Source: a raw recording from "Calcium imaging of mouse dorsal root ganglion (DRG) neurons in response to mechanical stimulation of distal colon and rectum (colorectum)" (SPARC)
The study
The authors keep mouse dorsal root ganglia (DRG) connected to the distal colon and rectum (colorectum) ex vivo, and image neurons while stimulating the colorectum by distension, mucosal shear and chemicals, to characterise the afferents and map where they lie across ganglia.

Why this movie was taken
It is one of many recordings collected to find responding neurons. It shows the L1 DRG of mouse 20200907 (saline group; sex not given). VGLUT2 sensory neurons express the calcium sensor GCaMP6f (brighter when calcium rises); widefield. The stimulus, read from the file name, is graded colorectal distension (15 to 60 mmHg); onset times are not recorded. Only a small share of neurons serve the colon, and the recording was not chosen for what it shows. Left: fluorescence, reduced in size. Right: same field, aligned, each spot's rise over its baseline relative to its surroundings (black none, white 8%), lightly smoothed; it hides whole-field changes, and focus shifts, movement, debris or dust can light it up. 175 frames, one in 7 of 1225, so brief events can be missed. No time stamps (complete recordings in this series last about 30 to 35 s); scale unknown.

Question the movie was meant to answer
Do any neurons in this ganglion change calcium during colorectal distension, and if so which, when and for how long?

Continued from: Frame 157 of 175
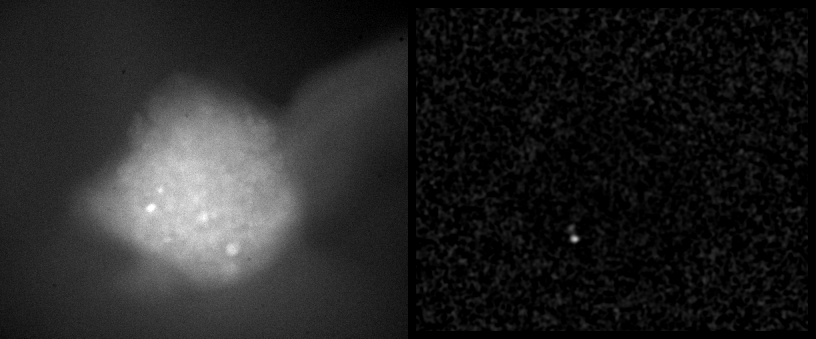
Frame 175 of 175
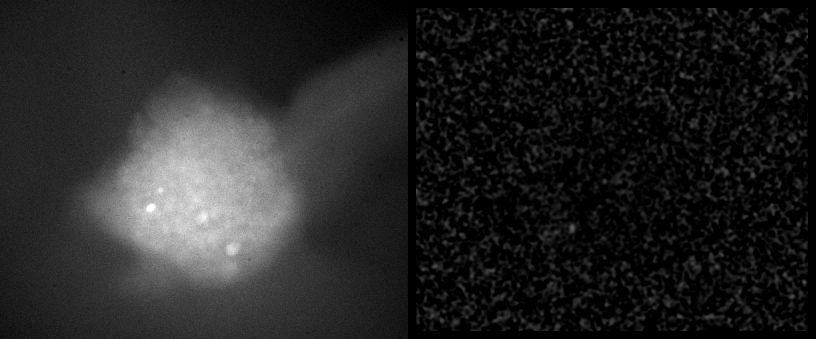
The inner marginal neuron finishes its third strong response and goes quiet: its rise is clearly weaker by frame 160 and almost lost in the grain by 163, about 1.2 s on the usual recording length. Spiking has probably stopped, leaving pumps and stores to restore resting calcium.

Its inward neighbour flickers on independently, just over 1% at 163, absent at 166, then back from about 168 to 175. With the marginal cell silent, sporadic low-level firing is the likeliest cause, though the stronger grain at 175 makes that last increase insecure. The deeper neuron and bright somata show no new response.

Overall, a handful of neurons showed transients of about 1 to 8 s, one of them responding strongly three times with smaller bursts before and between, while most of the ganglion stayed silent. That sparseness fits colonic afferents, but without pressure timing, distension-evoked and spontaneous firing cannot be separated.

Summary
The ganglion's sensory neurons carry spikes from peripheral endings toward the spinal cord. Spikes that invade a soma admit calcium, which GCaMP6f reports, and pumps and stores then clear it. Times assume the usual 30 to 35 s recording. After about 4 s of quiet, a neuron near the margin made a brief rise (frames 24 to 28) while a deeper neuron brightened faintly (23 to 34). A second marginal cell, just inward, fired intermittently from about 7 to 10 s (39 to 56). The deeper neuron responded at about 11 to 14 s (61 to 77) and again at about 17 to 25 s (91 to 132). An edge cell fired briefly (58 to 61, 69 to 77, 92 to 97). The inner marginal neuron, the one that blipped at 24, responded strongly three times, from about 14 s (73 to 114), 22 s (118 to 138) and 27 s (145 to 163), with a short burst between the last two (139 to 143). Its inward neighbour had its largest transient at about 25 to 27 s (135 to 145) and kept flickering to the end. These rises and decays fit spike bursts followed by clearance. Most of the ganglion stayed silent, and the active cells had largely returned to baseline by the end.

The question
The movie answers this partly. Some neurons do change calcium: most securely the inner marginal neuron (peaks near frames 98, 122 and 150, lasting roughly 3 to 8 s each), the deeper neuron (61 to 77 for about 3 s, 91 to 132 for about 8 s), its inward neighbour (39 to 56, 135 to 145, smaller later peaks) and the edge cell (69 to 77, 92 to 97). A site farther inside (105 to 109) is probable. The brightest soma's rises (58 to 113, 115 to 135) are not responses: they follow a loss of light over the whole field, background included, almost exactly, and other bright somata follow it too. Without pressure timing, the movie cannot show that distension caused any response, set thresholds or prove that these cells serve the colon.

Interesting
1. The field lost light in steps (57 to 60, 65 to 69, 115 to 118) and regained it (131 to 136). The inner marginal cell's second response began about two samples after the last loss began and ended as the light returned; its first began shortly after the loss at 65 to 69. Someone or something moving at a pressure change could link them, or it is chance: the third response had no light change, and a second recording of this ganglion showed repeated transients with no such dimming. That the dimming is not calcium is sure; the link is a low-confidence guess. Logging valve state and room light with each frame would settle it.

2. The inner marginal cell loaded in stages at first, half its height in about a second and its peak after about 4 s, but in one upstroke of about 0.8 s the second time. Stronger drive or residual calcium could explain this. The difference is fairly sure, its cause uncertain. Pair imaging with soma or axon recording and repeat identical distensions at varied intervals.

3. Three somata lying close together were mostly active at different times: the inward cell fired while the inner one was silent (39 to 56) and was nearly silent during its first long response, yet the two overlapped near 140, the inward cell leading. They could serve neighbouring gut fields or be near each other by chance; tight coupling looks unlikely. Asynchrony is fairly sure, a shared target is a guess. Retrograde tracing from the colorectum and local probing would map their fields, and gap-junction blockers would test coupling.

